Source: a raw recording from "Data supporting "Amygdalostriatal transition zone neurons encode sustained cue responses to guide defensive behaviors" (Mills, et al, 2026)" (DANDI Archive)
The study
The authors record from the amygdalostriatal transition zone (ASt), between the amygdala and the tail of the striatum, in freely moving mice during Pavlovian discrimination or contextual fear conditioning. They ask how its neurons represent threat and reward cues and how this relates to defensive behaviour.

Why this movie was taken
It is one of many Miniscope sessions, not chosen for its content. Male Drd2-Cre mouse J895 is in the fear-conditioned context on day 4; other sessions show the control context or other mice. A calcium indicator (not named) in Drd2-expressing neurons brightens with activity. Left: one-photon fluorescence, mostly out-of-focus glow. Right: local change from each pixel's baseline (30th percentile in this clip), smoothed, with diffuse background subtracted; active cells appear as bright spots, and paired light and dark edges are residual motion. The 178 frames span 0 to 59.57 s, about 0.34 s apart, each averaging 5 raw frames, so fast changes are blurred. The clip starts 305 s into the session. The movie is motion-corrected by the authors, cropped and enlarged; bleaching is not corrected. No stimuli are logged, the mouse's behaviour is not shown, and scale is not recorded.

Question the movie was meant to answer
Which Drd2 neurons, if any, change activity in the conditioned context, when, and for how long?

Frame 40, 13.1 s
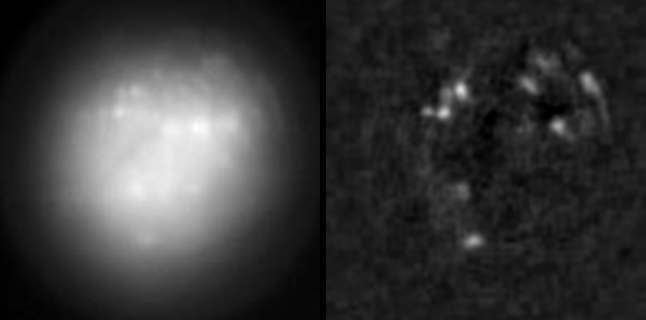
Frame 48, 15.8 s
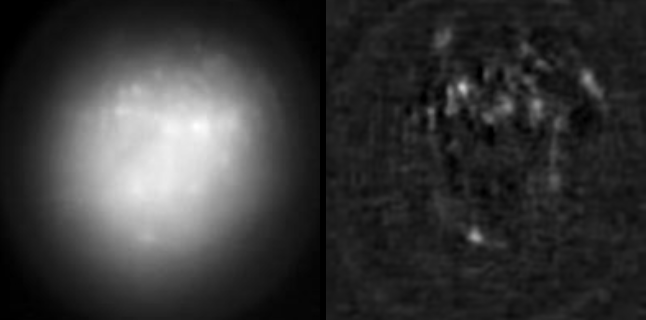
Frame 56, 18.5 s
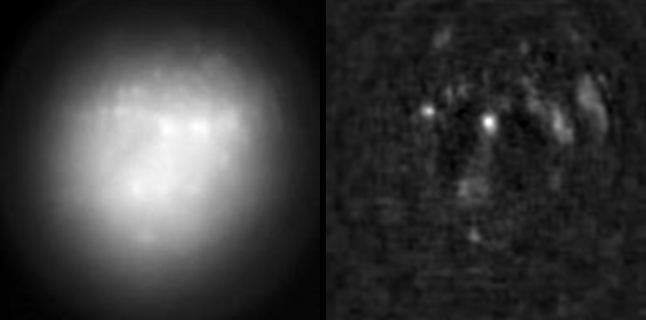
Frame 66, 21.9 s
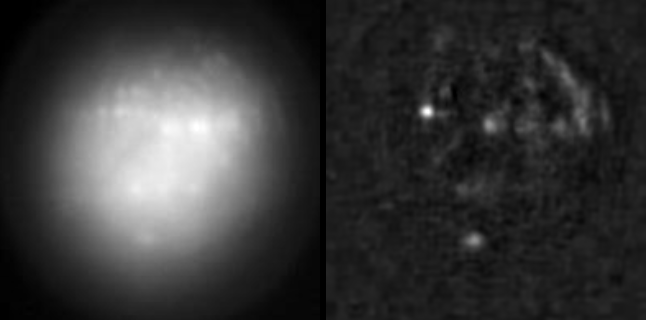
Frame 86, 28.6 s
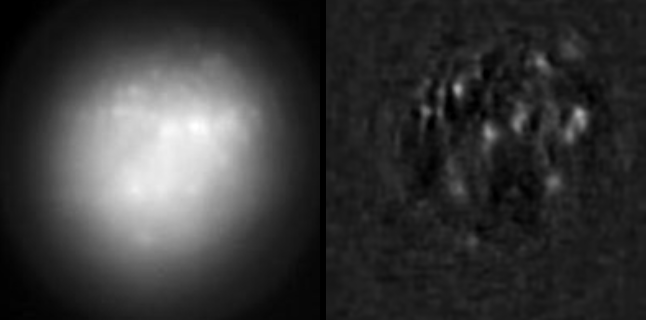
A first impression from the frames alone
The recurrent cluster neuron fires its later bouts around episodes of tissue displacement. Seen: the opening neuron restarts near 14, 28, 39 and 52 s. Ripple episodes occur near 14-15, 28, 34-40 and 47-54 s, so all four restarts touch one. The cell is already bright at 13.1-13.5 s, just before the first ripples, and at 39-43 s it stays bright after the ripples ease. It is also compact and decays slowly, so ripples alone do not make the signal. Inference: this neuron may be recruited when the mouse moves, changes posture or leaves immobility. The 11-14 s spacing would then be the spacing of movement bouts rather than an internal rhythm. The notes treat ripples only as a nuisance. Ripples fill a large part of the minute, so chance overlap is likely enough to need a test, and the ripples near 34 s and 58 s have no matching bout onset.

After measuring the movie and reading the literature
Too few cell flare-ups to link to motion
One deep-brain mouse neuron really does light up four more times in a minute, but four events are too few to say whether this goes with small shifts of the image, and those shifts are not a measure of the mouse's behaviour.

The two measurements that would settle this, scored behaviour and whole-session displacement, are not in the clip. What follows rests on four events of one cell in one minute.

Seen. The cell that opens the movie is a real, recurrently active neuron. It restarts 4 times, at about 12, 27, 37 and 51 s, each time at the same place to within about one enlarged pixel, rising in about a second and fading over several. Local registration barely changes its trace. So tissue motion did not make the bouts. The first reader's times, 14, 28, 39 and 52 s, are nearer the peaks than the starts.

Seen, but weak. All 4 of 4 restarts lie within 2 s of an eye-marked ripple episode, but such windows fill 69% of the minute and shifted controls match this at P=0.17; with data-defined episodes and 1 s tolerance only 2 of 4 hit. Two starts come before the ripple, two come 3-4 s into it, and one large episode has no restart. This is not evidence for a link, and not against one either: when I planted onsets on episode starts, the test found them in at most 7% of runs.

One pattern runs against a simple no-link reading. Frame-to-frame displacement is unusually low in the 2 s before the restarts (lower than all 160 shifts) and tends to be raised in the 3 s after (P=0.006-0.100), whichever onset definition and motion mask is used. It was found after many windows were tried, does not survive correction, and the latency to the next displacement peak is unremarkable (P=0.07-0.23).

Could processing have produced it? The left panel averages 5 raw frames, so order below about 0.3 s is lost; the right panel, and so the ripple trace, is also smoothed over 3 frames, which blurs ripple timing by about a frame. The 60 s excerpt limits the count to four. The authors' rigid correction leaves only residual displacement, so large well-corrected movements are invisible and slow drift counts as displacement. These limits could create or hide the timing link, but not the bouts.

Other movies. Of 5 opened, J917 alone shows displacement rising after events (13 merged events, P=0.019), not significant after correction; the rest are absent or opposite.

Untested: any cause. Recruitment by movement, posture or leaving immobility is inference. The paper reports no correlation of ASt activity with freezing bouts in this task and few motor-aligned neurons in electrophysiology, while the nearest opened paper finds movement-onset responses in a minority of neighbouring indirect-pathway neurons. A true link would therefore be a new case of a known kind. The deposited behaviour video and pose tracks can decide it.

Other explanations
1. Cell recruited around movement or just before it (about 30%). For: low speed before onset in 4 of 4 combinations of definitions, raised speed in the following 3 s (P=0.006-0.100); about 16% (27/173) of neighbouring Adora+ neurons respond at movement onset in habituation. Against: n=4, found after the fact, fails correction; latency to the next speed peak is not special (P=0.07-0.23); the authors find no correlation of ASt activity with freezing bouts. Untested: the trace is residual displacement after rigid registration, not behaviour.
2. A third factor, such as posture, arousal or breathing, drives both (about 12%). Not testable here.
3. Bouts made by tissue motion (under 3%). Against: one fixed centroid, no paired dark edge, survival after registration, mixed displacement direction (cluster dx -0.65, -0.51, +1.99, -0.94 px). Defocus cannot be measured directly.
4. Bright cell biasing the motion estimate: unlikely, since removing its neighbourhood changes little (r=0.999 and 0.990), though masking all cells weakens some speed results (0.044 to 0.100).

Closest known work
PMC9897731 (opened, passages; nearest): ventral tail striatum, male mice, miniscope. A subset of Adora+ indirect-pathway neurons responds at movement onset after freezing (27/173, about 16%, habituation without tones). Same: indirect-pathway cells near the amygdala, fear task. Differs: region definition, tone conditioning, scored movement. Left as new, if it were true: one ASt Drd2 cell starting in stillness before displacement rises.
PMC13592531 (opened, passages): same data; group-level null for freezing bouts; differs in using scored behaviour and not one cell or image displacement.
PMC11057506 (abstract only): striatal neurons during self-initiated movements.
PMC9265215 (abstract only): movement shakes one-photon fields and harms signal analysis.

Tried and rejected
Motion making the bouts: rejected.
'Ripples do not trigger bouts': withdrawn as a conclusion, because planted links to ripple starts were found in only 0-7% of runs. Power for onsets planted on speed peaks was 76% with no jitter, 36% at ±1 s and 14% at ±2 s (narrow window); the single planted success in a check overstated it.
J907: strong with simple smoothed-panel onsets, gone with registered traces and masked motion (P=0.11).
J917: 22 events from 10 of 10 event-bearing cells, below 1/160; leaving out one 20-frame block gives P=0.056; merging near-simultaneous events leaves 13, P=0.019, 10 of 13 followed by above-median speed. The block test in a check used older, smoothed-panel onsets. Not significant after correction for 5 movies x 3 windows.
Other windows that disagree: J908 control, P=0.031 high at onset; J908 conditioned, P=0.019 low after onset; J895 control, P=0.062 high before onset (n=9).
Main movie, simple onsets from 25 sites: speed before onset also very low (z -2.8), weaker with the 33 registered events (P=0.06).

